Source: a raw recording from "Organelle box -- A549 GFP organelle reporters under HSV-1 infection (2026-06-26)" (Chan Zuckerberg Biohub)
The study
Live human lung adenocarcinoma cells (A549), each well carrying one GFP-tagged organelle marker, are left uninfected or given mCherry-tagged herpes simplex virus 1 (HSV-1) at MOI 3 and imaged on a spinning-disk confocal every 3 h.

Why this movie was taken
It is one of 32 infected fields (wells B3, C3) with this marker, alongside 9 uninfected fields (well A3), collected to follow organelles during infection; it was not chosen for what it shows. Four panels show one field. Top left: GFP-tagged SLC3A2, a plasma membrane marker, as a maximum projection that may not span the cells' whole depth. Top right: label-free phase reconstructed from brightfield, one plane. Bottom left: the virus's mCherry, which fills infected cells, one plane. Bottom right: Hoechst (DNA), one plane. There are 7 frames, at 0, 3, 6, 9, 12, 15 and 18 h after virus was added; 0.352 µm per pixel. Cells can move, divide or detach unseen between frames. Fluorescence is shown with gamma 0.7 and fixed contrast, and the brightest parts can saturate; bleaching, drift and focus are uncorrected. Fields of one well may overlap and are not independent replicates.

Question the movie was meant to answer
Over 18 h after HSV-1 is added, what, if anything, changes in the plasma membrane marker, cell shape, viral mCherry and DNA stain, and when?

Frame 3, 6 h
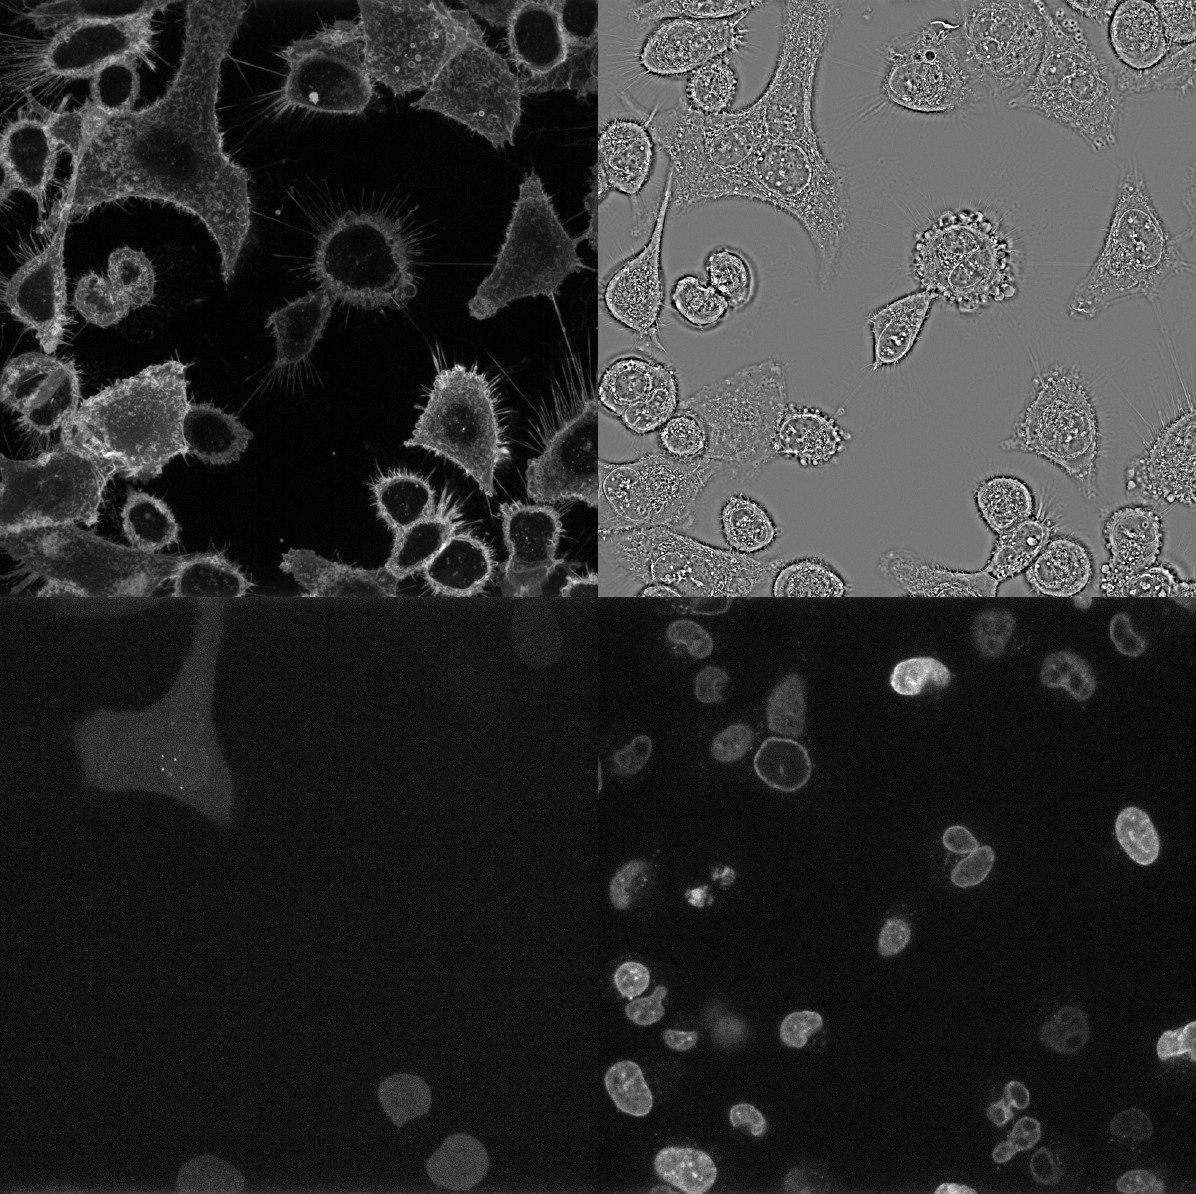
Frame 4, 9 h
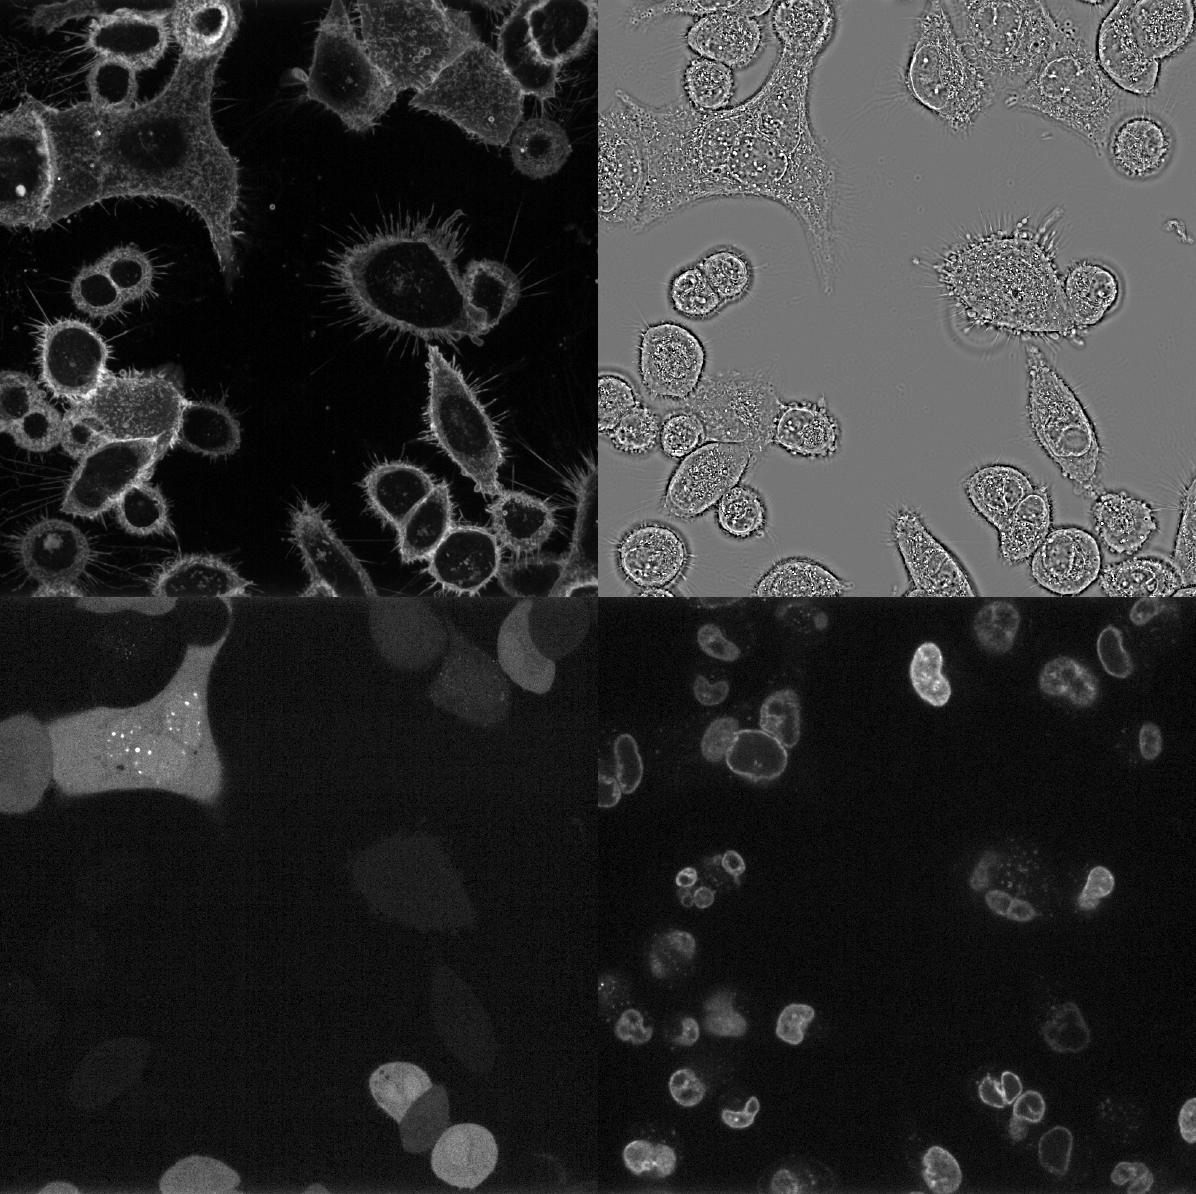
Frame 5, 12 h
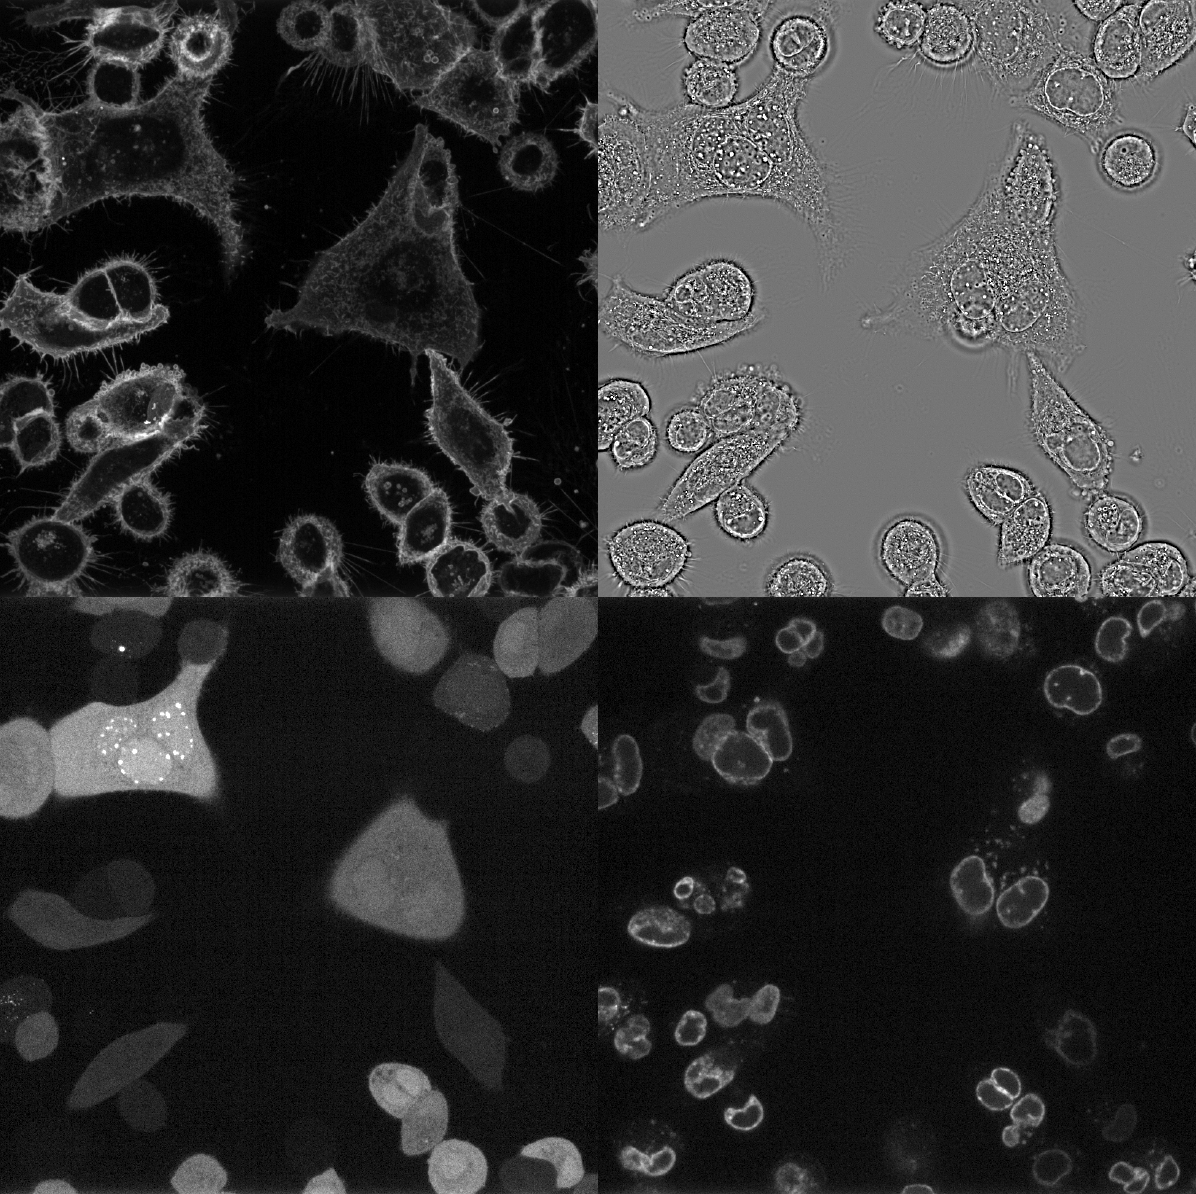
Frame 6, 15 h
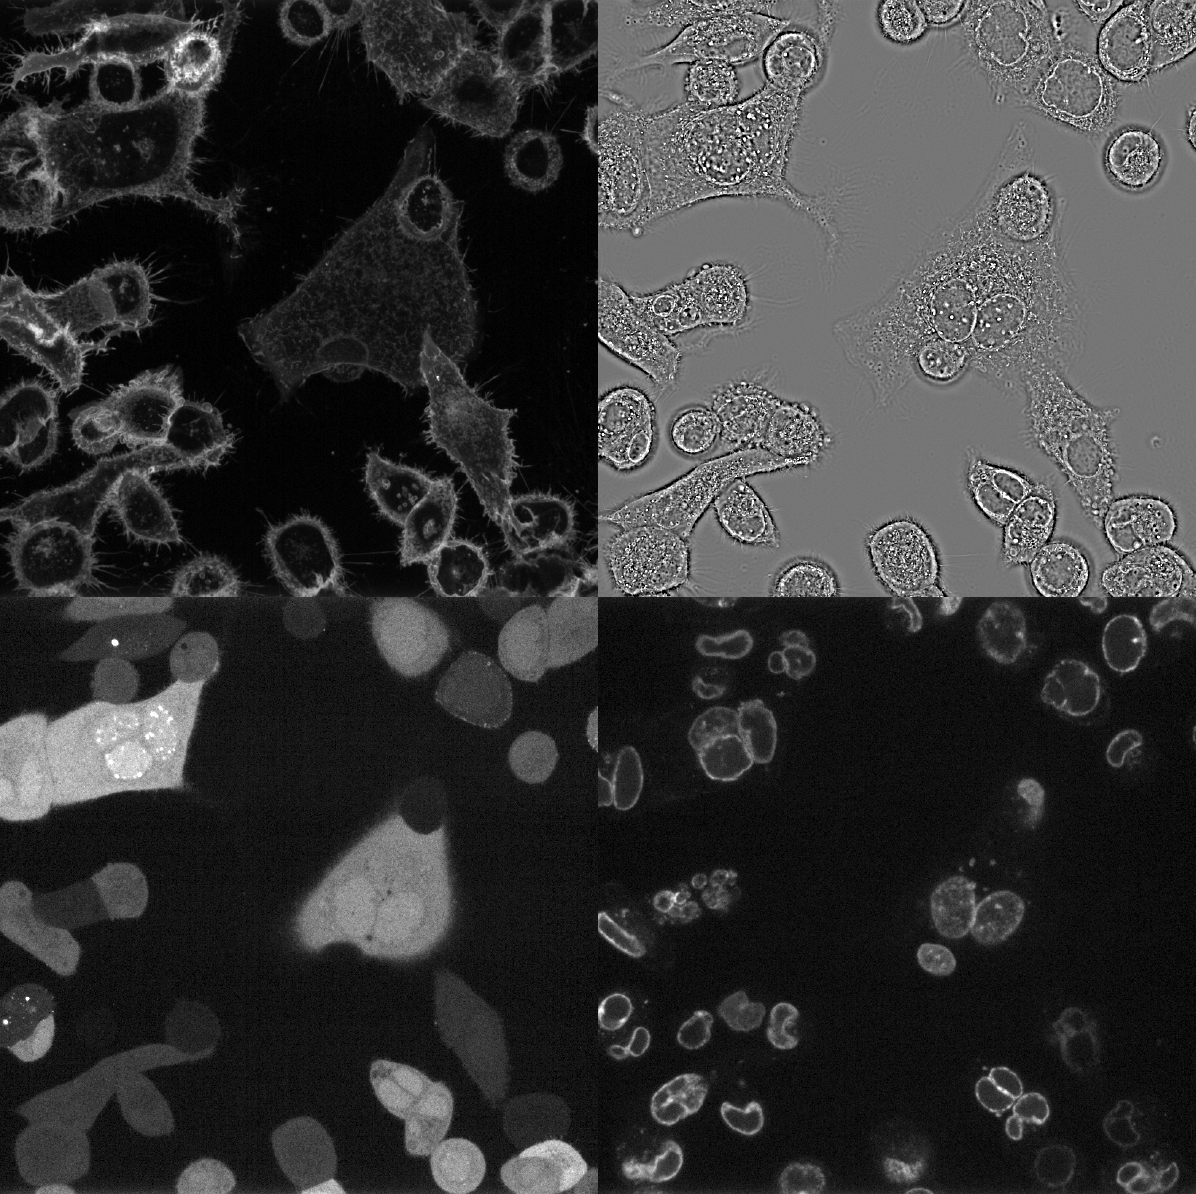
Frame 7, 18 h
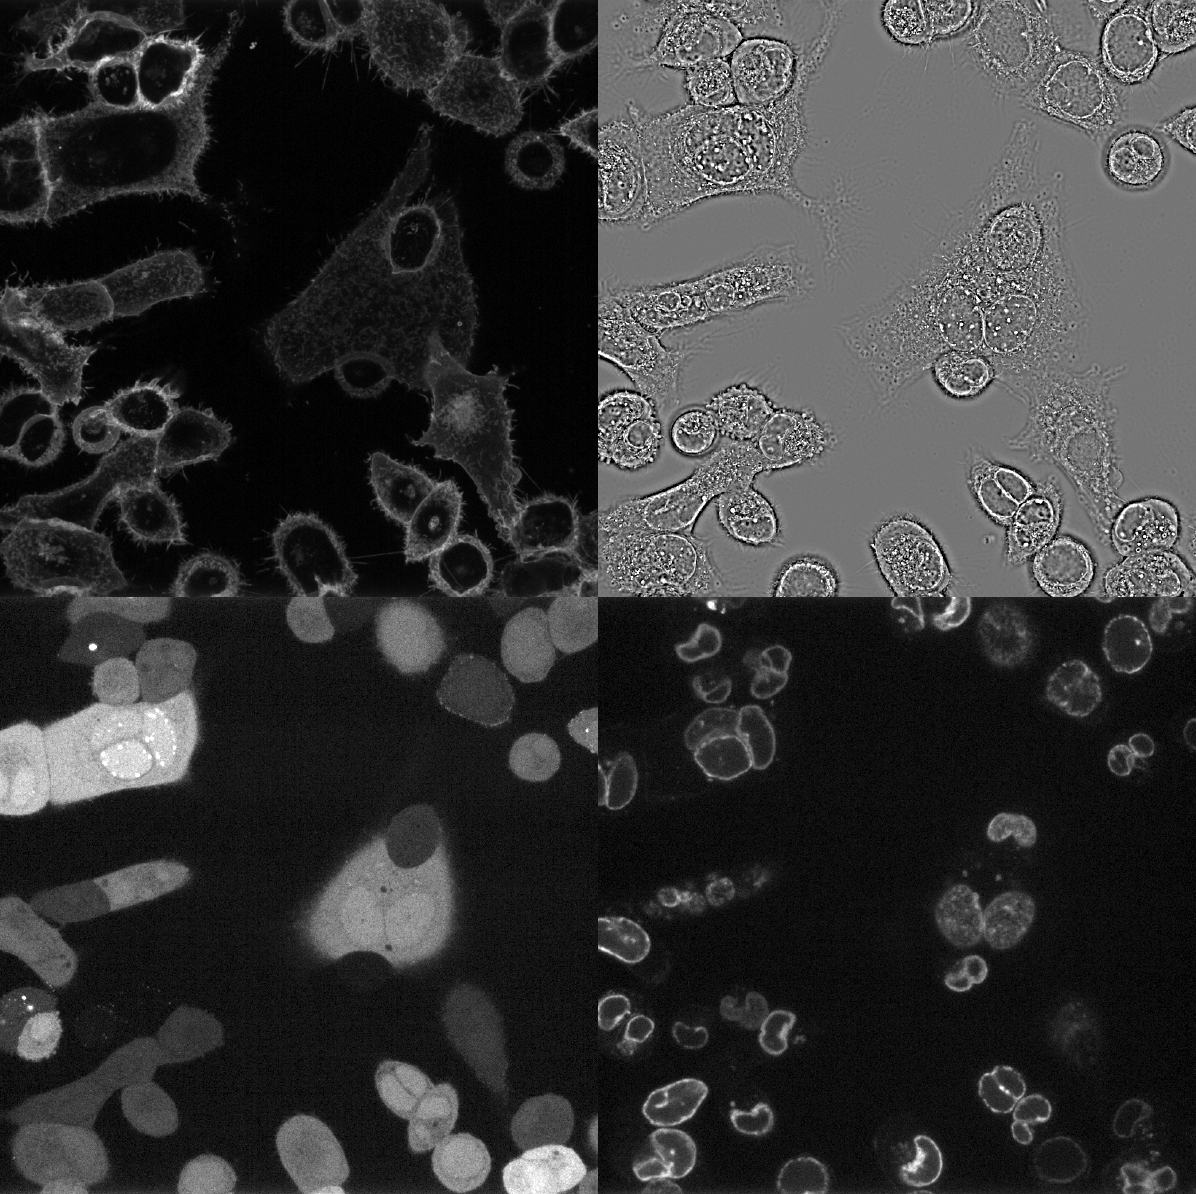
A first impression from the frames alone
Nuclei apparently sharing one cytoplasm follow different infection courses. Seen: the large nucleus has rim-confined DNA and the first mCherry puncta at 6 h. A second nucleus acquires puncta and clears from 9 h. The third has puncta but keeps filled, patchy DNA to 18 h. Known: HSV-1 replication compartments displace chromatin. Inference: viral gene products made in one cytoplasm should reach all three nuclei, so the difference points to a limit inside each nucleus, such as genome number, time of genome arrival or local silencing. A single multinucleate cell is a natural control for cytoplasmic differences.

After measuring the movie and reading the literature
Nuclei in one merged cell stay unequal
Three neighbouring cells appear to merge into one 3 to 6 hours after herpes virus was added, and one nucleus that was already ahead before the merger stays ahead of the slowest for at least several hours; this is seen in one cell, with one less certain case in another well.

What could not be tested comes first. No marker of viral genomes or replication, no z-stack and no membrane test exist here, and frames are 3 h apart. The cause of the difference between nuclei is therefore open, and fusion is inferred. The evidence is 1 cell, with 1 weaker case.

Three separately outlined cells stand at the site at 0-3 h; from 6 to 18 h there is one outline. mCherry is level across it at 6 h (83-94, outside 20), while a touching neighbour shows a step and a wall at 9 h. So the proposed natural control is flawed: the nuclei entered the shared cytoplasm with different histories. Nucleus A was already hollow at 3 h (core/rim 0.33) and B and C were filled (1.24, 1.15). At 9 h A is 0.21, B 0.53 and C 0.79. By 15-18 h C is patchy with a rim, so it is late and not spared.

Could one optical plane have made this? In part, yes. Sharply focused uninfected nuclei have median 0.74 and blurred ones 1.13. A's 0.56 at 0 h falls in that normal sharp range, and a binucleate cell in the same movie looks fuller again as it flattens. Two points survive matching for sharpness. A at 3 h lies below all 13 sharp uninfected nuclei. C at 9 h has a sharp free edge and reads 0.79, where 42 of 43 sharp mCherry-bright nuclei are at or below 0.56. At 12-18 h C's edge is not sharp, so its delay then cannot be separated from focus. The GFP panel is a maximum projection and could hide overlap; the mCherry panel is one plane and argues against it.

In field_B_3_6 a hollow and a filled nucleus share an mCherry outline at 9 h (0.29, 0.65) after being apart at 6 h. Later values there do not hold a stable gap. One pair that began alike cleared together by eye. In field_B_3_11 two cells that looked joined at 9 h later separated, so one frame of shared mCherry is weak evidence.

B and C were alike at 3-6 h and then parted. Their 9 h gap (0.26) is near the 0.22 found once between nuclei of an uninfected binucleate cell, so a limit inside the nucleus is possible but not shown.

Staggered onset between cells is published (PMC5671993). What is left is following unequal nuclei through an apparent merger, which needs z-stacks and labelled genomes in many such cells.

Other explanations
1. Optical plane and nuclear shape produce much of the apparent difference: about 20% as the main cause, and certain as a contributor. For: core/rim falls with sharp focus even in uninfected nuclei; the main binucleate cell goes from 0.40/0.29 at 12 h to 0.64/0.62 at 18 h as it flattens. Against, at 9 h only: C's sharp free edge, sharp puncta and an outline matching phase, with 42 of 43 equally sharp bright nuclei at or below 0.56.
2. A limit inside each nucleus (genome number, arrival time, silencing), the first reader's idea: about 25% as a contributor, mainly to B against C. For: alike at 3-6 h, then 0.53 and 0.79 at 9 h. Against: that gap of 0.26 is close to the 0.22 seen once between two nuclei of one uninfected cell (0.67, 0.89; 0.92, 0.97 at another frame); 4 of 9 neighbouring mCherry-positive pairs at 9 h differ as much. At 12 h the gap is 0.34-0.42 and 0 of 23 pairs reach 0.42, but C is out of sharp focus then. Not tested.
3. Separate cells overlapping in projection: about 10%. For: the case in field_B_3_11. Against: level mCherry that rises together, five frames, no wall; mCherry is one plane.
4. An older multinucleate cell moved in: about 3%; three outlines were at the site before.
5. Bleaching or display: below 2%; ratios compare nuclei within a frame.

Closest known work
Nearest opened: PMC5671993 (passages): HSV-1 mCherry onset differs by more than 3 h between cells filmed in time-lapse. Same: staggered courses. Differs: separate cells, not nuclei in one merged cell, in the passages read.
PMC6832731 (opened, passages): chromatin moves to the edge as replication compartments grow, around 4 h in Vero cells. Same nuclear change; no merged-cell comparison in the passages read.
PMC13556964 (opened, passages): review of HSV-1 syncytia; no per-nucleus timing in the passages read.
PMC4810564 (opened, passages): superinfection exclusion; a possible mechanism only, untested here.
PMC5138200, PMC10901367: not opened (abstracts); few genomes start per cell, and kinetics vary between cells.
Left as new: nuclei of unequal stage followed through an apparent merger, in 1 cell plus 1 weaker case. Ten searches found no direct report, but older polykaryocyte work is poorly covered.

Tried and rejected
My earlier claims of a lag lasting 9-12 h, and of uninfected binucleate nuclei simply matching: narrowed after checks. In a check only the two other7 frames at 6 and 12 h located both nuclei; the other5 and 0 h entries matched wrong nuclei or missed one and are not used. Whole-population core/rim change overstates the infection effect because focus differs between wells and times; even mCherry-low nuclei in infected fields at 6-18 h have median 0.78 against 1.04-1.12 in uninfected fields, so the sharp-edge comparison is used instead. Automatic outlines of C at 15-18 h (straight cut, spill into a neighbour) were backed by discs. Edge width in patchy or touching nuclei is unreliable. Puncta as replication compartments: unproven. Phase registration of the label-free panel was meaningless.

